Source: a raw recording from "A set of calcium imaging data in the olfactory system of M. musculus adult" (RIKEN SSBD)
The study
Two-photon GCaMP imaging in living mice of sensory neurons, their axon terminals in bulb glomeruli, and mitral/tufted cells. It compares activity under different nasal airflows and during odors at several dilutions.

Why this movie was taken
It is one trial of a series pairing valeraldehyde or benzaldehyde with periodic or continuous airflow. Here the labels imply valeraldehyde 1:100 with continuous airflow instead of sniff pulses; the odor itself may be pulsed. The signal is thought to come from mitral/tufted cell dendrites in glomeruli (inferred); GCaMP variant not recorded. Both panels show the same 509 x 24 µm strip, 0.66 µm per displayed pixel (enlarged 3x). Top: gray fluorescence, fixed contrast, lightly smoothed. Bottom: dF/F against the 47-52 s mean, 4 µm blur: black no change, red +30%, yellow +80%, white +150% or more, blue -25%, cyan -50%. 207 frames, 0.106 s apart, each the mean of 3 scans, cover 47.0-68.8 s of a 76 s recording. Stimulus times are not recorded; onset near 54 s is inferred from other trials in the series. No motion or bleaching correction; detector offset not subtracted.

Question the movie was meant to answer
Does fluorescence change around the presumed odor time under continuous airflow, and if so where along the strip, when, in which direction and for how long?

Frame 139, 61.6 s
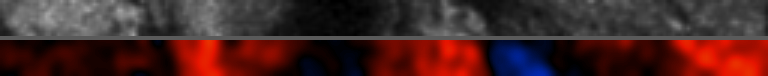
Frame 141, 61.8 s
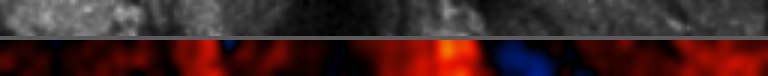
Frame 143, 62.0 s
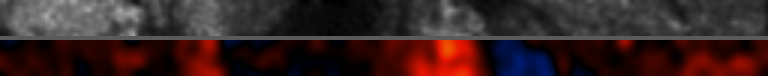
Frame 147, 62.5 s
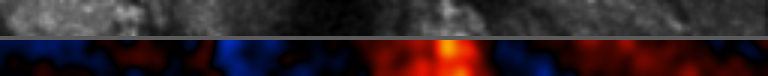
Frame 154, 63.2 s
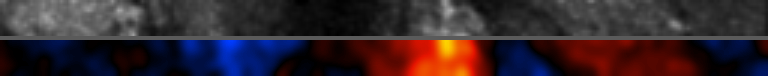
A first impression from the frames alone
Persistent calcium activity begins only after the odor response has collapsed and outlasts the movie. Seen: after the last odor pulse the band neuropil empties to about 8-12% (61.3-61.4 s). It then climbs again within about 0.3 s and holds about 35-55% in its core for more than 7 s, without the 0.6 s rhythm, while both strong responders empty. The notes report the same in a repeat valeraldehyde trial but not in benzaldehyde trials. Established: GCaMP decay cannot produce a new rise after near-complete clearance. Inference: an odor-specific offset response or self-sustained firing of external tufted or other tufted cells, working as a short afterimage of valeraldehyde. The preceding drop implies a gap or brief inhibition before the persistent state starts. Residual odor would be expected to keep the other strong domains raised too, unless this receptor is much more sensitive, so a high-affinity receptor responding to lingering odor remains a rival.

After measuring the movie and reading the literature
Glow returns after the smell pulses end
In one small spot of a mouse's smell relay, activity nearly stops when the odor pulses end, then rises again and stays up for at least seven seconds, in 2 of 2 trials with valeraldehyde in steady air and in 0 of 2 with benzaldehyde; the cause is untested.

Untested first: there is no receptor-axon recording, blank trial or structural channel, so the cause is unknown. What is seen is a calcium event in one field of view.

During valeraldehyde pulses a glomerular band beyond the dark gap responds strongly to each 0.6 s pulse. When the pulses stop it falls nearly to rest (+15% at 61.4 s), climbs again, and stays at +63% (core about +80%) until the movie ends at 68.8 s, with almost no decay and no rhythm. The first reader's observation is right, though its amplitudes were low and the full rise is slower than stated. The left domain does not brighten, landmarks move by at most a quarter pixel, and the increase is +22 counts before any normalisation. It has the same fine map as the band's own spontaneous fluctuations. Indicator decay cannot cause a second rise, and scan averaging and smoothing cannot make a plateau. The excerpt does hide its end.

It occurs in 2 of 2 continuous valeraldehyde trials and 0 of 2 continuous benzaldehyde trials, although benzaldehyde also drives the band strongly. All four trials show a dip and recovery; only valeraldehyde ends above baseline. In continuous air the plateau is thus odor-dependent. In periodic air it is less clear: the band is raised after valeraldehyde (+45%) and also after benzaldehyde (+35%), one trial each.

Those periodic trials weaken the proposal of self-sustained tufted-cell firing but do not exclude it. Post-odor activity follows the 0.6 s rhythm with larger swings: peaks go from +21% to +86% after valeraldehyde. Troughs rise too, from -21% to +4%, and deconvolution gives a raised floor or none depending on the assumed indicator decay. The strong right-hand domain, empty in continuous air, stays about +100% and rhythmic. I therefore favour, at about even odds, stronger drive by whatever arrives with the air: residual odor on a sensitive receptor, or a changed response to air.

I looked for opposite after-maps of the two odors and withdrew that claim. The negative correlations in continuous air do not clear a circular-shift test, and the sign reverses in periodic air.

Seconds-long odor-specific OFF activity in mouse mitral/tufted glomeruli is in print (PMC13066794), and glomerular OFF responses were reported earlier (PMC3578271). What may be new is one glomerulus that is ON, nearly silent, then persistently raised, with a form that changes with airflow. The source paper could not be read and may plot these trials; labels and stimulus times are inferred. Receptor-axon imaging in the same glomerulus and odor-free flow switches would decide.

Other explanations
These overlap and do not sum to 100%.
1. Lingering valeraldehyde on a sensitive receptor (about 35%). For: odor-dependent in continuous flow, rhythmic in periodic flow, right domain also raised in periodic flow. Against: in continuous flow the domain with the largest odor response (+4.35) empties to -0.04 and the band plateau barely decays; a saturated receptor could explain both.
2. Bulbar OFF response by release from inhibition or gain change (about 30%). For: A2 and cols 165-180 drop below baseline while the band and cols 188-222 rise (trials 21, 22). Against: ON and OFF patterns are not anticorrelated within trials (-0.03, -0.03, +0.68, +0.88, +0.51, +0.46).
3. Self-sustained tufted/external tufted firing (about 20%). For: tonic, abrupt, same map as spontaneous fluctuations, raised troughs in periodic trials. Against: strong rhythm with larger swings in 2 of 2 periodic trials; a sustained state modulated by air is not excluded.
4. Switch from pulsed to continuous flow alone (about 8%). For: the weakly responding left domain in continuous trials is rhythmic only during odor, so flow may itself be pulsed then. Against: 2 of 2 benzaldehyde continuous trials show that rhythm without a plateau.
5. Axial motion, focus, bleaching (about 3%): see checks.
6. Slow GCaMP decay: excluded for the re-rise, because the band first fell to +0.15/+0.18.

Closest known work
Nearest, PMC13066794 (opened at passages): mouse M/T glomerular calcium shows odor-specific OFF activity lasting seconds or longer; release of inhibition is suggested. Same: signal, seconds-long post-odor activity, some glomeruli suppressed. Different: there ON and OFF sets are nearly mutually exclusive and anticorrelated; here one glomerulus is ON, dips, then is raised again, and ON/OFF are not anticorrelated. I saw no periodic versus continuous airflow comparison in the passages read; the whole paper was not read. Left as possibly new: that single-glomerulus sequence and its dependence on flow.
PMC3578271 (opened at passages): 2% of 91 responding glomerular regions and 3% of responding juxtaglomerular cells had OFF responses, described as transient in cells. Same: offset-locked calcium in mouse bulb. Different: not ON-then-persistent.
PMC4294165 (not opened): sustained afterdepolarizations in accessory bulb mitral cells; a lead for intrinsic persistence.
PMC3027679 (not opened): nasal flow reshapes bulbar odor responses; a lead for flow dependence.

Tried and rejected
Rejected as sole causes: lateral motion (a check failed on a library argument), frame duplication, saturation, bleaching, indicator decay, F0 normalisation or detector offset, flow switch alone (benzaldehyde controls).
Withdrawn from my own first draft after checking: 'the two odors leave opposite after-maps'. The correlations (-0.55 to -0.62 in continuous flow) are reached by 6-12% of circular shifts, and the two odors' after-maps correlate at +0.58 in periodic flow. Also withdrawn: that activity returns to rest between puffs, and that a dip is common to all trials.
Valeraldehyde after-maps agree between the two continuous trials (r 0.99) but only weakly between continuous and periodic (0.26). Rhythm phase was not used: one trial per condition.

